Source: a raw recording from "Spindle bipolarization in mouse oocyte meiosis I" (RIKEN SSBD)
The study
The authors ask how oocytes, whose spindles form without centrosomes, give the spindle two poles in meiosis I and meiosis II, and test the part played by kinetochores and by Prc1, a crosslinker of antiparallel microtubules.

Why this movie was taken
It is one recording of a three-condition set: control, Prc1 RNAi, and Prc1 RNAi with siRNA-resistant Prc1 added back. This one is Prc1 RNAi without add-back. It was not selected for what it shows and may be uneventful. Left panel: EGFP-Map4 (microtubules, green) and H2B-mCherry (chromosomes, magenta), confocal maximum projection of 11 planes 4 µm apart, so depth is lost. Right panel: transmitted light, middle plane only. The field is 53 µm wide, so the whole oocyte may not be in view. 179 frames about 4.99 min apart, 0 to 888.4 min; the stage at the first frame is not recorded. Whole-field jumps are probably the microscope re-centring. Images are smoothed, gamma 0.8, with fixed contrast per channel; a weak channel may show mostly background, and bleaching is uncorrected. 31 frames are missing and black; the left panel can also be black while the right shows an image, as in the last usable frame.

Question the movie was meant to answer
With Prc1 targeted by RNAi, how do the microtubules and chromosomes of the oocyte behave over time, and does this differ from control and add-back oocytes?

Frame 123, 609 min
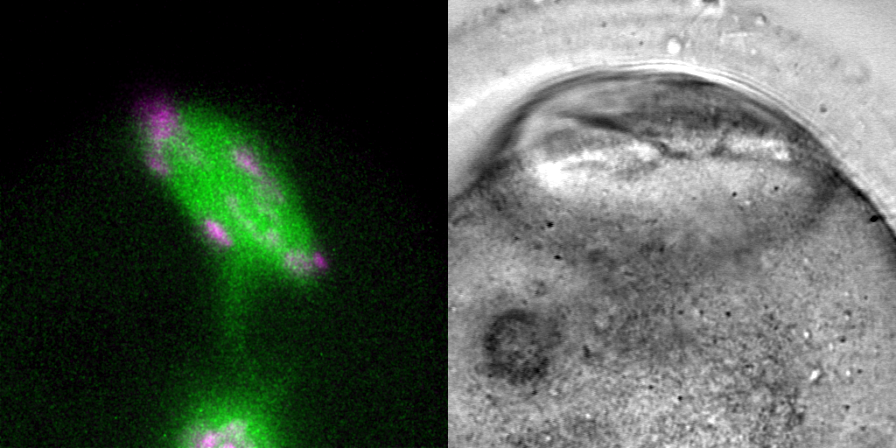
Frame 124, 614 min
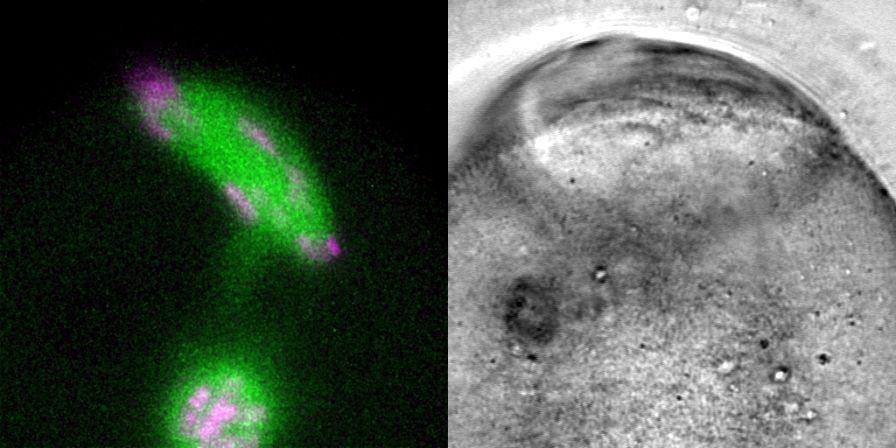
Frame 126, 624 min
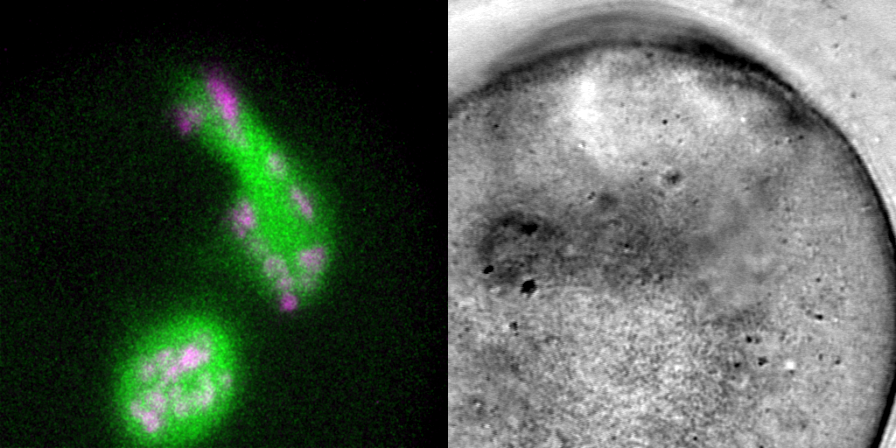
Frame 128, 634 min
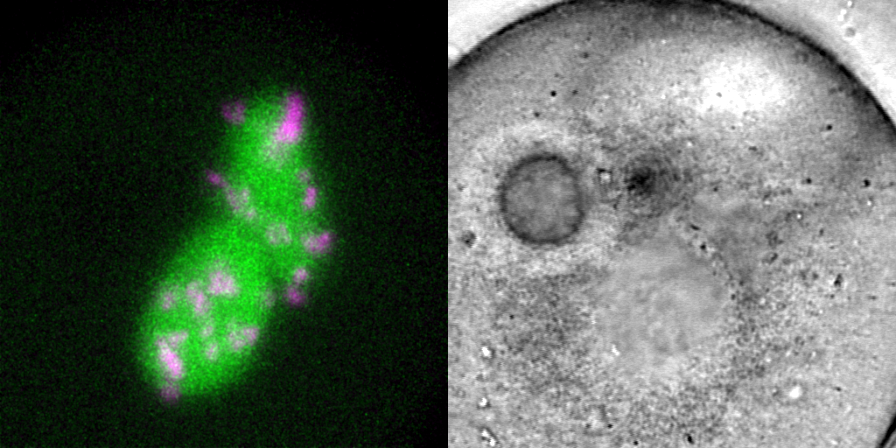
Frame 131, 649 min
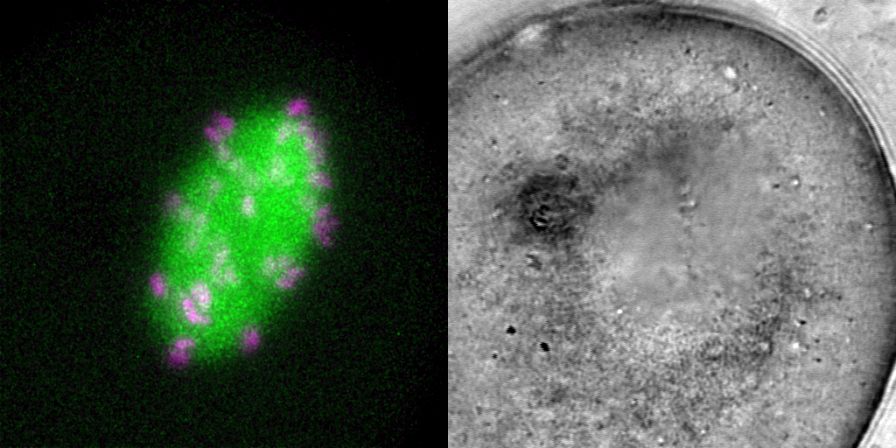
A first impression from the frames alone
Two chromosome-bearing arrays dock end-to-side, after their connecting bridge has disappeared, and become one mass. At 614 min the faint bridge reaches the flank of the outer array rather than its tip, and it is no longer discernible at 624 min. The inner end of the outer array then comes against the side of the inner mass by 634 min, the notch fills, and one oval remains by 649 min. The docking point therefore does not look like the old central spindle shortening. Inference: new contacts between microtubules, captured by motors and remaining crosslinkers, could join the arrays even under Prc1 RNAi, or cytoplasmic recoil could bring them together first. The maximum projection cannot exclude overlap at the earliest contact, although the single later mass makes fusion likely.

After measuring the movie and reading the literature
Two chromosome-bearing microtubule masses rejoin after failed division
In one mouse egg treated to remove Prc1, polar-body budding collapsed and the two separated chromosome-bearing microtubule masses became one again, while a faint remnant of their old connection was still measurable in the last image before they touched.

Limits come first. This is one event in one oocyte, the frame of first contact is missing, and mechanism is untested. Whether the arrays dock at the old bridge or beside it cannot be decided.

In meiosis I a mouse oocyte pinches half its chromosomes into a polar body. Here, under Prc1 RNAi, a bulge forms and relaxes. Two chromosome-bearing microtubule arrays that had been pulled apart become one mass. This is seen in 1 of 1 Prc1 RNAi movie and 0 of 2 comparison movies, a control and an add-back, which extrude a polar body. The control's later fall to one object is loss of polar-body Map4 signal.

The merger itself is secure: two objects through 624 min, one from 634 min to the last measured frame, area 540 then 533 um2 at contact. The notch then fills and the mass rounds. The files are maximum projections of 4 um planes, smoothed, with fixed contrast. Projection could fake the first contact, but not easily the single oval that lasts hours. Contrast largely explains why the bridge seems to vanish.

That disappearance is not supported. The bottleneck between arrays dims from 58 to 26 between 589 and 619 min. At 624 min a stub on the outer array's flank reads 43.5 against 19.3 at matched distances. With a fitted glow model the excess 2.9-3.8 um from the outer array is 22.1, against at most 6.8 elsewhere, and an excess remains on the midline between the arrays. Against this, a simple gap average shows none (29.1 against 29.6); the model result weakens with a mask of 90 and fails with 110; and excess values overlap those of the control and add-back. So remaining bridge signal is probable, and an unbroken strand is unproven.

The claim of a new docking place is untested rather than refuted. By 634 min the contact is 16.2 um long and covers 0.49-1.04 of the outer axis. It includes the bridge root (about 0.72) and the point of nearest approach (0.86). The inner mass's near end meets the outer array's flank.

The simplest explanation, inferred, is that cytokinesis fails, the furrow regresses, and two arrays in one M-phase cytoplasm merge with some bridge remnant present. Recoil and a shortening remnant cannot be told apart.

The source paper, the nearest one I opened (PMC7253481), already reports that Prc1-depleted oocytes fail to complete cytokinesis, citing the figure this movie belongs to. I found no mention of rejoining in the passages read, though the unavailable figure may show it. What is left as new is a small one: the timing and geometry of rejoining in a single oocyte.

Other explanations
Exclusive alternatives to the 70% account. (1) Bridge truly lost, then new contacts at another place (first reader): about 10-15%. For: gap average without excess at 624 min, missing frame 127, nearest approach at 0.86 rather than at the root. Against: flank stub and midline excess at 624 min. (2) Bridge lost between 624 and 634 min, then new contacts at or near the old root: about 10-15%; falls in the missing frame, so neither supported nor excluded. (3) Overlap in projection without joining: under 5%; area is conserved at contact and one oval persists over 230 min. Within the main account, a remnant that actively shortens is a sub-case that this recording cannot separate from recoil. The 'disappearance' seen in ordinary display is mostly a contrast effect.

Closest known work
Nearest, opened by keyword: PMC7253481 (source). Same: Prc1-depleted mouse oocytes that enter anaphase I and fail cytokinesis, rescued by add-back. Left as new: only the time course of rejoining and the measured bridge remnant in one oocyte, which its Supplementary Fig. 7e may already show. PMC3878103 (opened by keyword): MKlp2 inhibition, polar-body failure with cytokinesis begun but not completed, arrest at MI or anaphase/telophase I; rejoining not found in passages read. PMC10979585 (opened by keyword): KIFC3 antibody reduces polar-body extrusion, KIFC3 interacts with PRC1 in midbody formation; no match for regress, retract, merge or fuse. PMC6065292 (Kif4a, abstract only): failed polar-body extrusion. From memory, not retrieved: dynein-dependent fusion of neighbouring spindles in Xenopus egg extract; a lead only.

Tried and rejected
Tests needed and their outcome. (a) Do two objects become one and stay so: passed, 1 of 1. (b) Is there bridge signal above glow at 624 min: gap average failed; matched-position stub test passed (43.5 v 19.3); finer glow model passed at mask 60, partly at 90, failed at 110. (c) Does excess separate this movie from control and add-back: failed. Ridge excess was broad there (medians 0.087, 0.107; maxima 0.335, 0.337) and glow-model excess overlapped. The path bottleneck at gaps of 4.6-5.5 um did separate frames 124-125 (0.194, 0.135 of mask mean) from control (0.089-0.116) and add-back (0.033-0.067), but a membrane lies between the masses there, and frame 126 has no gap match in the control. (d) Is contact at the bridge root: undecided; my earlier claim that it is was withdrawn after a check. (e) Motor or recoil forces: not runnable, as the stage re-centres and there is no fixed landmark. Control object count falls to 1 from frame 152 through loss of polar-body Map4 signal, not merger.

